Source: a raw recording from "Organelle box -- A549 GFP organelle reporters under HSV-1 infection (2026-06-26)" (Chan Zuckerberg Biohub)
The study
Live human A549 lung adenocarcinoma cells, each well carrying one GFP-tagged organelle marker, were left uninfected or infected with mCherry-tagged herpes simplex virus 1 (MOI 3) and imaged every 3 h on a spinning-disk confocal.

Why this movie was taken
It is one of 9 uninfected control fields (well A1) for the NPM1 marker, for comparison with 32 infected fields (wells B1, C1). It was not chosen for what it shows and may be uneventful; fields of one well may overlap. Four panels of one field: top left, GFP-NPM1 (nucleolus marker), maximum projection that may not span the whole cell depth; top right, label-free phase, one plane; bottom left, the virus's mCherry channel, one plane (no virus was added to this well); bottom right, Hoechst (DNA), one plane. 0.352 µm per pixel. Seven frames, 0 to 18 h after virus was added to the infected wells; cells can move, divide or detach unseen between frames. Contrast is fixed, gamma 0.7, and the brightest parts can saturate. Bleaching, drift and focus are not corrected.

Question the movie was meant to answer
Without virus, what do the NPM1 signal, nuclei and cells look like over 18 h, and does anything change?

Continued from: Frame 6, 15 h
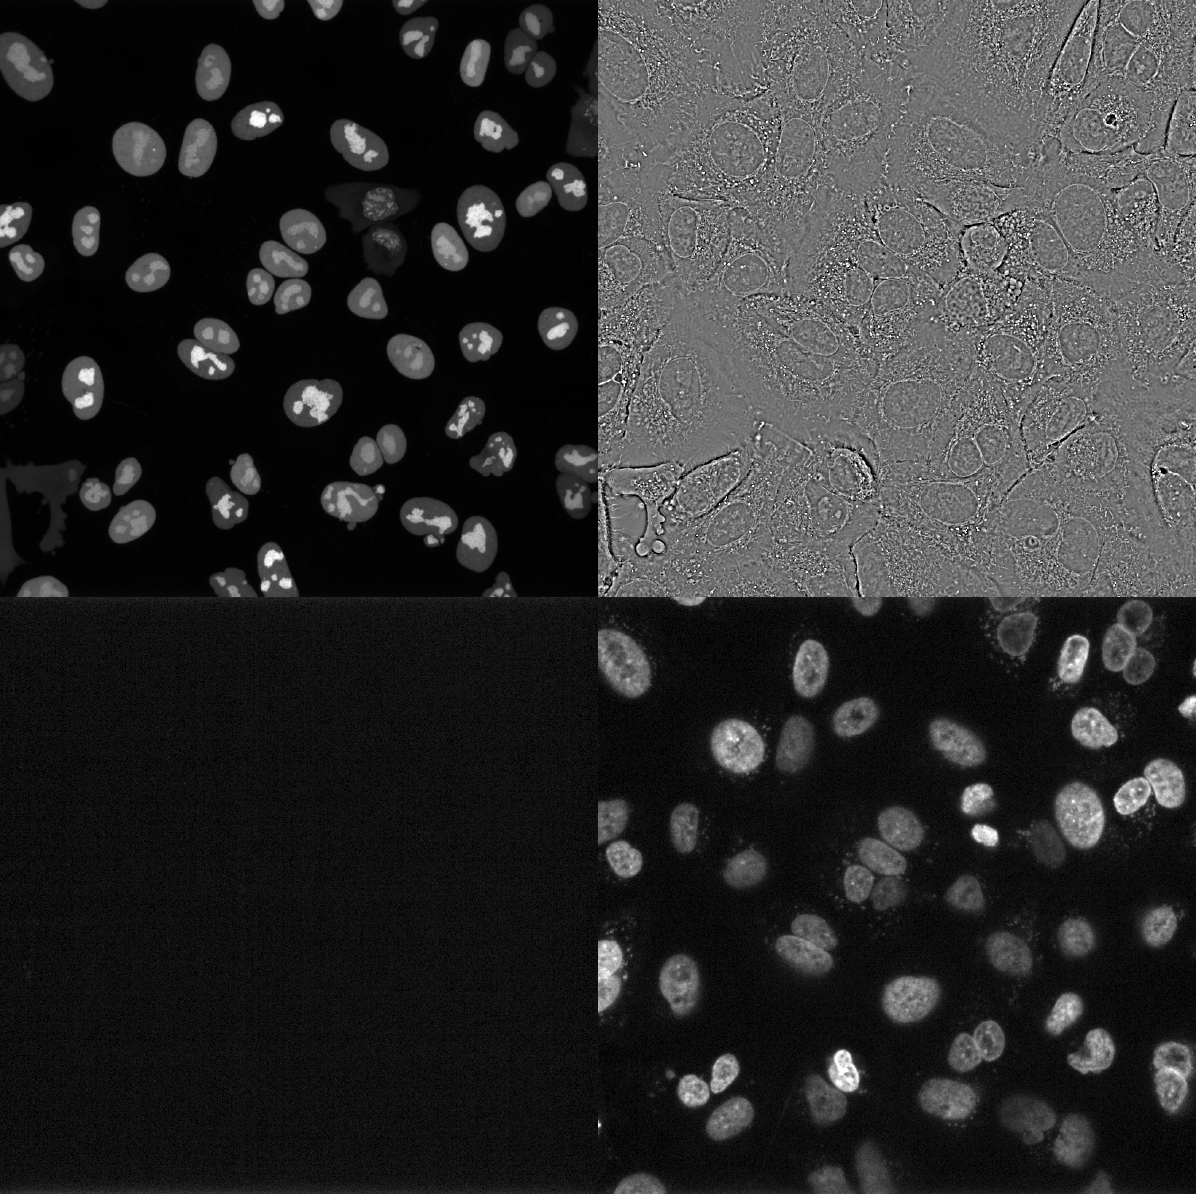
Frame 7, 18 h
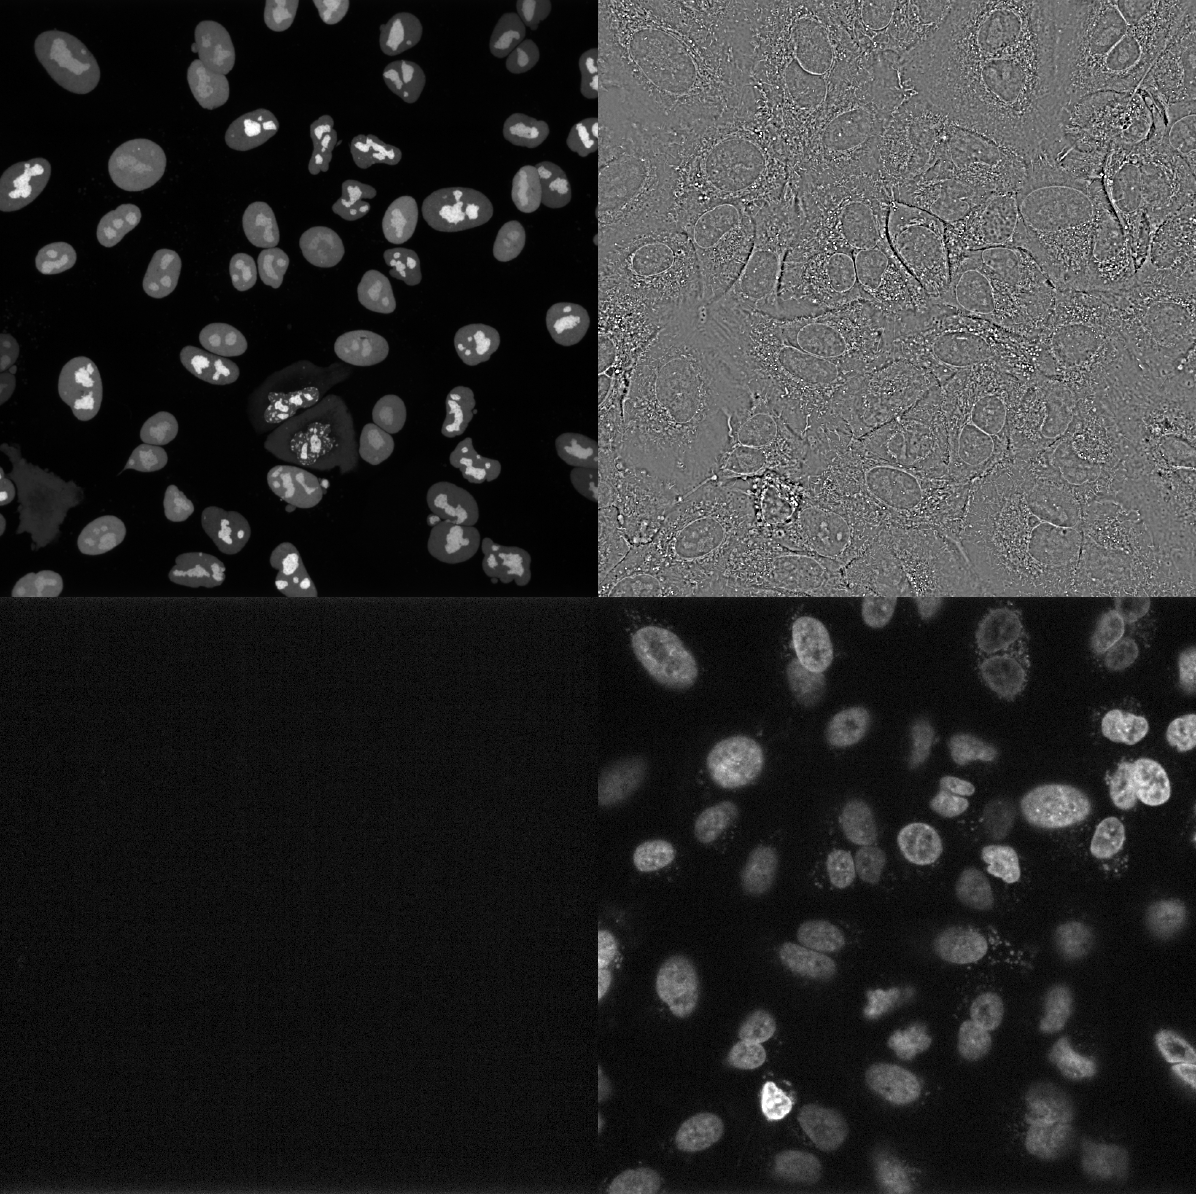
The uninfected cells are still cycling at 18 h. The large central cell with prominent nucleoli at 15 h has probably become two daughters, whose GFP-NPM1 lies in the cytoplasm, in many nuclear foci and already in larger nucleoli, so reimport and rebuilding overlap. The 15 h telophase pair has apparently finished both steps, with nuclear NPM1 and compact nucleoli in lobed nuclei. Above them, two new irregular nuclei have replaced a large nucleus that still had bright nucleoli at 15 h, so this division probably ran from nucleolar loss to nuclear NPM1 within 3 h. In the central cluster, one rounded nucleus has almost lost nucleolar contrast as chromatin gathers at its rim, suggesting prophase.

The bright-Hoechst cell has retracted and its cytoplasm is coarsely granular. Its nucleus, now about 97 µm², is no smaller than the bright-Hoechst nucleus of 9 h, and its nucleolus still stands out as it did at 15 h. Early death is possible, but the beaded cells seen earlier respread, so reversible retraction is as likely. The flat lower-left cell lies largely in view yet shows neither Hoechst above background nor a nuclear outline in phase, favouring an anucleate fragment that cannot reimport NPM1 over mitotic exit.

The micronucleus and budded nucleus persist. Without virus, then, nucleolar loss was mostly mitotic and reversible, and mCherry stayed empty apart from one binucleate cell's faint granules.

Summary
Nucleoli assemble around transcribed ribosomal DNA. From other work, NPM1 forms their outer granular component (PMC4786410) and exchanges with the nucleoplasm. At mitosis, CDK1 stops rRNA transcription (PMC4449194) and NPM1 is released; it is reimported afterwards as prenucleolar material gathers at active rDNA.

These A549 cells started (0 h) in an incomplete monolayer, in interphase with compact, lobed nucleoli. By 3 to 6 h they had spread into the gaps, with retracted cells respreading. From 6 h they divided out of step, raising the nuclei in view from about 40 to about 60 by 18 h, although migration across the edges contributed. New daughters held NPM1 in the cytoplasm and in many small nuclear foci (6, 9, 15 and 18 h), and pairs followed to the next frame had returned it to the nucleus and formed larger nucleoli. Two nuclei with nearly uniform NPM1 at 9 h, probably in prophase, were followed by daughter pairs at 12 h. No death was certain; one retracted, granular cell at 18 h may be an early case.

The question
Uninfected cells keep nucleolar NPM1 throughout interphase but migrate, become denser and divide; mitosis briefly disperses NPM1. The movie answers this clearly in outline and only partly in detail. The 0 and 18 h frames show nucleoli in nearly all nuclei at both ends; 6 to 9 h shows reassembly most directly, and 9 to 12 h shows loss and rebuilding. mCherry stayed essentially empty, apart from faint granules in one binucleate cell, probably autofluorescence. At no time did more than about 9% of measured nuclei have nearly uniform NPM1. In one infected field compared (B1, field 7) that share rose from a third to 95% by 18 h as mCherry appeared. Diffuse NPM1 in a single cell would therefore not indicate infection, but a lasting loss across a field would. Five interphase nuclei followed for 15 to 18 h dimmed by about 4 to 29% in mean NPM1, from bleaching, nuclear spreading or real change. Three-hour sampling hides most mitoses and makes some lineages uncertain; one field gives no population rate; and Hoechst focus and saturation limit intensity comparisons.

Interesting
1. Chromatin fragments beside the 6 h daughters apparently became a lasting micronucleus. A nearby nucleus carried an NPM1-positive side body already at 0 h and gained a bud by 12 h, so such defects predate the imaging. A bright-Hoechst cell had a DNA thread at 9 h. Segregation errors could explain all three, but the link is a guess. Image every 5 min with histone and lamin markers, varying Hoechst and light dose.

2. The flat cell at lower left held NPM1 without a visible nucleus at 18 h, after showing a small DNA-positive body at 15 h. It may be an anucleate fragment from failed cytokinesis or tearing; confidence is moderate, because the nucleus was only sought in one Hoechst plane, though phase shows no nuclear outline either. Test with Hoechst z-stacks and a membrane marker.

3. The central 18 h daughters had large nucleoli among many small foci while NPM1 remained cytoplasmic. Coexistence is clear; some rDNA sites restarting earlier, or growing by fusion, is speculative. Image telophase every minute with UBF and fibrillarin markers, with and without a polymerase I inhibitor.

